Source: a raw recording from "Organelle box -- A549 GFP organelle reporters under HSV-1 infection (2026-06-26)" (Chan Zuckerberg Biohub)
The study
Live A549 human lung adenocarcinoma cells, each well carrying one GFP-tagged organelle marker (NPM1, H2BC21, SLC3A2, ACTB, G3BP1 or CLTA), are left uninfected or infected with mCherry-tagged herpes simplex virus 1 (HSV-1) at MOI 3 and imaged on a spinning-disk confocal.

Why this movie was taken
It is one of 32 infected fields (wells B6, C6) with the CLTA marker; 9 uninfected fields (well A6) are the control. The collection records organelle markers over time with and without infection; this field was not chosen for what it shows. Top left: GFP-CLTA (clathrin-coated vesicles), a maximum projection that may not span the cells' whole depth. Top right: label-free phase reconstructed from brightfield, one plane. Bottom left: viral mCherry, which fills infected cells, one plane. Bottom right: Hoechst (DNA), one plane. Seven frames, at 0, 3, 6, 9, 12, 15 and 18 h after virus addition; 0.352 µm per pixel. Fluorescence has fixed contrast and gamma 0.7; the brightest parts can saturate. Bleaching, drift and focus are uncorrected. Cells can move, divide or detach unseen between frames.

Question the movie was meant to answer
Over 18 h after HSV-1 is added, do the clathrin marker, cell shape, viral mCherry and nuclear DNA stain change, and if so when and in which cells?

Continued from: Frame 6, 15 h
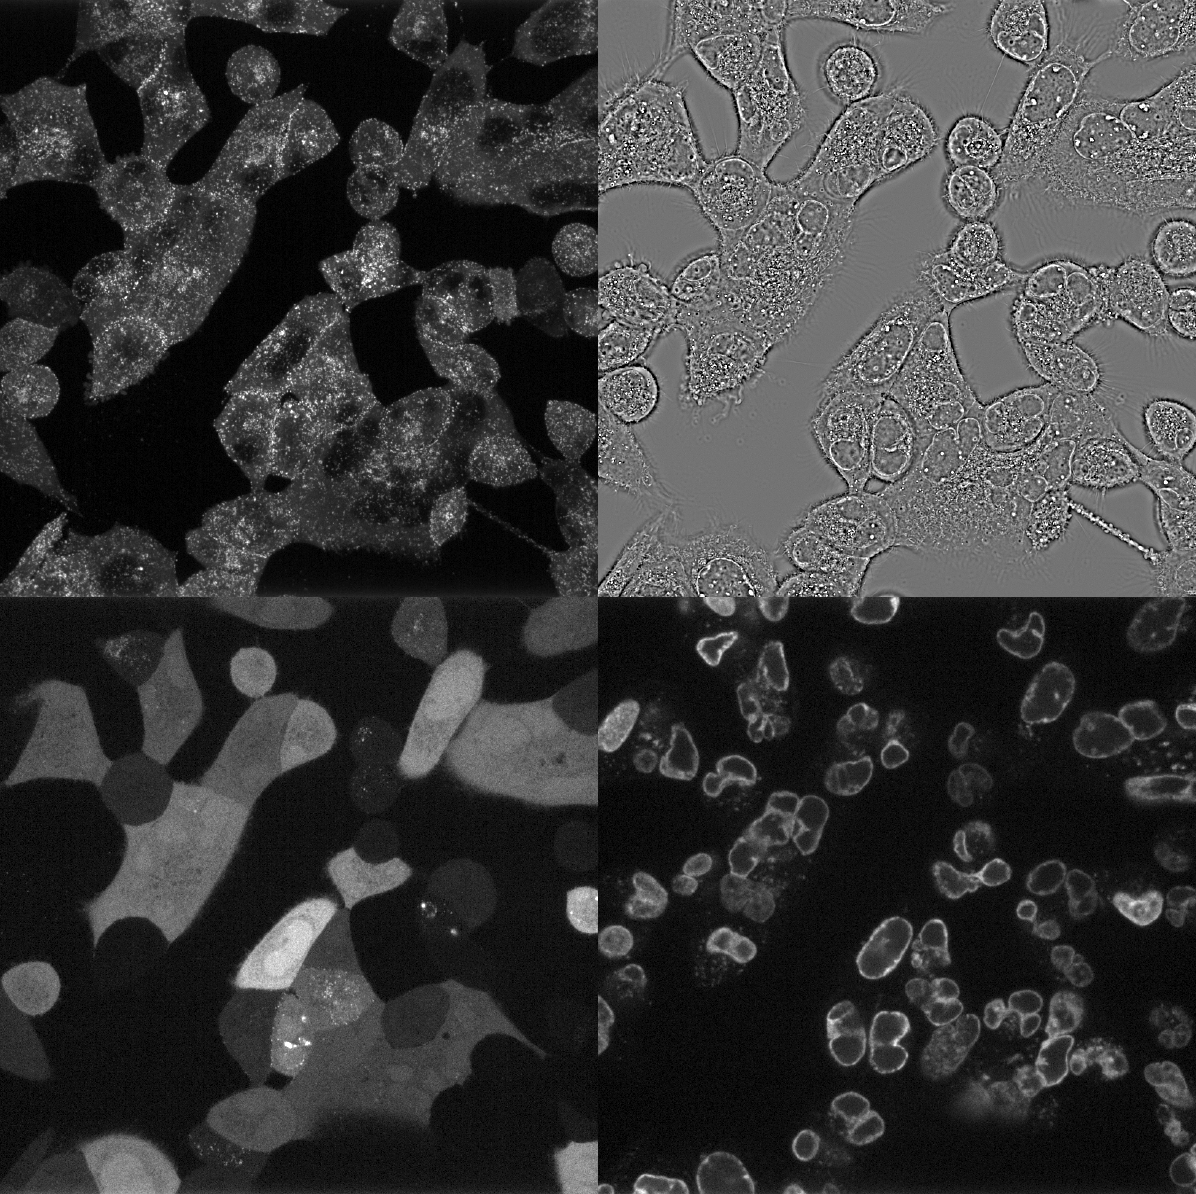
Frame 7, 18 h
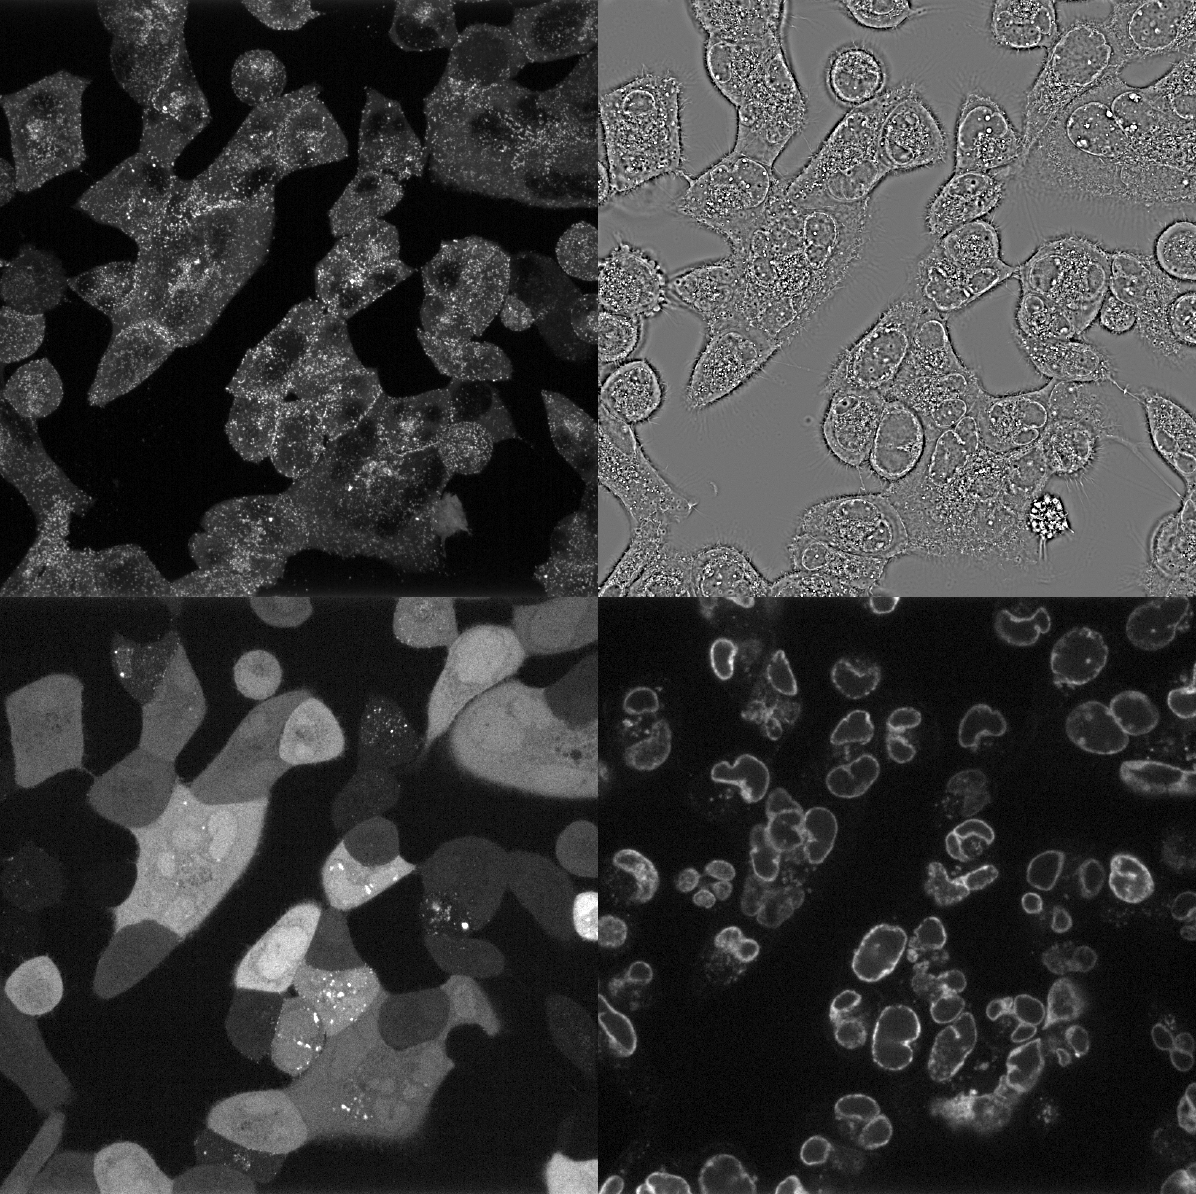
Infection is now advancing mainly in the late-starting cells, while the early leader levels off. The elongated cell's cytoplasmic mCherry is unchanged since 15 h and unclipped, so its reporter has genuinely plateaued. The multinucleate body gains more than half again, its several nuclei standing out above the cytoplasm, and the dim cells beside it brighten two- to fourfold. Sharp intensity steps still separate them, so their cytoplasms remain unmixed.

Foci have coarsened in the bent-nucleus cell's upper neighbour and newly formed in the wedge-shaped cell above the elongated cell. Their growth in brightly expressing cells favours accumulating reporter or viral assemblies there, but lysosomes remain possible. Hoechst rims mark about three-quarters of measurable nuclei, including in dim cells.

Rounding is partly reversible: the ball-like pair right of centre and the round cell above the multinucleate body have respread. By contrast, a cell with no mCherry above background at lower right has collapsed into a dense granular body; clathrin there is mostly diffuse and Hoechst is speckled, probably marking death of uncertain cause. Elsewhere clathrin puncta persist, so its coats survive 18 h without general loss, while compact juxtanuclear clusters stay scarce.

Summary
Clathrin-coated vesicles sort membrane in these A549 cells while HSV-1 takes over their nuclei for gene expression and genome replication. At 0 h the spread cells carried scattered clathrin puncta and compact juxtanuclear clusters, and many nuclei were already lobed or fragmented. By 3 h cells were starting to draw in, before any viral reporter was visible; gaps then grew from about 4% of the field at 3 h to 16% at 6 h and a steady 37–38% from 12 h. At 6 h mCherry was just detectable in a few cells, and some nuclei showed hollows with Hoechst at the rim, probably host chromatin displaced by replication compartments. About sixteen cells were mCherry-positive at 9 h. By 15–18 h most cells carried some mCherry, at very different levels, and rimmed nuclei were widespread. Some rounded cells respread, a multinucleate body left of centre formed between 9 and 12 h, probably by fusion, and one reporter-negative cell collapsed at 18 h. Clathrin puncta lasted throughout, while compact juxtanuclear clusters fell from about thirty to ten or fewer, suggesting that sorting compartments dispersed without general coat loss.

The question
Largely answered. mCherry is absent at 0 and 3 h, faint at 6 h, patchy at 9 h and widespread by 15–18 h. Clear Hoechst rims go from none at 3 h to nearly half of measurable nuclei at 12 h and three-quarters at 18 h, including in dim cells. Shape changes begin by 3 h, before the reporter, then both rounding and respreading occur regardless of mCherry level. Two other infected fields, one from another well, repeat the gaps, rims and cluster loss. Two uninfected fields show none of these: their cells spread to close gaps, at most one nucleus per frame looked rimmed, and compact clusters persisted. The changes therefore go with infection, although the controls come from one well and started sparser, and cell thickness can still blur clathrin clusters. HSV-1 is known to disperse the Golgi in other cells [PMC5572415]. Three-hour gaps limit tracking.

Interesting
1. Nuclear hollowing can precede clear mCherry: a round cell left of centre had a rimmed nucleus at 12 h with reporter barely distinguishable from background, and became positive by 15 h. The central cluster's dim cell was hollow at 9 h and stayed dim at 18 h. Reporter brightness may therefore misjudge infection stage. Moderately sure; stain ICP4 and ICP8 with EdU in matched infected and uninfected cells, and test acyclovir.

2. Neighbours keep sharp mCherry steps, yet a group left of centre went from one or two positive cells beside negative ones at 9 h to one evenly filled multinucleate body at 12 h. Broad, evenly filled multinucleate bodies also appear in another field of this well. Local fusion is likely but was not caught happening, and fusion is rare with wild-type HSV-1 [PMC5962101]; mix two differently labelled populations, image every few minutes, and compare a fusion-defective gB mutant.

3. mCherry foci were faint in the bent-nucleus cell at 6 h and bright by 9 h, later coarsened in its upper neighbour, and also formed in a cell right of centre with little diffuse signal. They may be viral assemblies in bright cells and endocytosed or lysosomal reporter in dim ones. Growth is clear, identity is a guess; co-label LAMP1 and capsid, and use correlative electron microscopy.

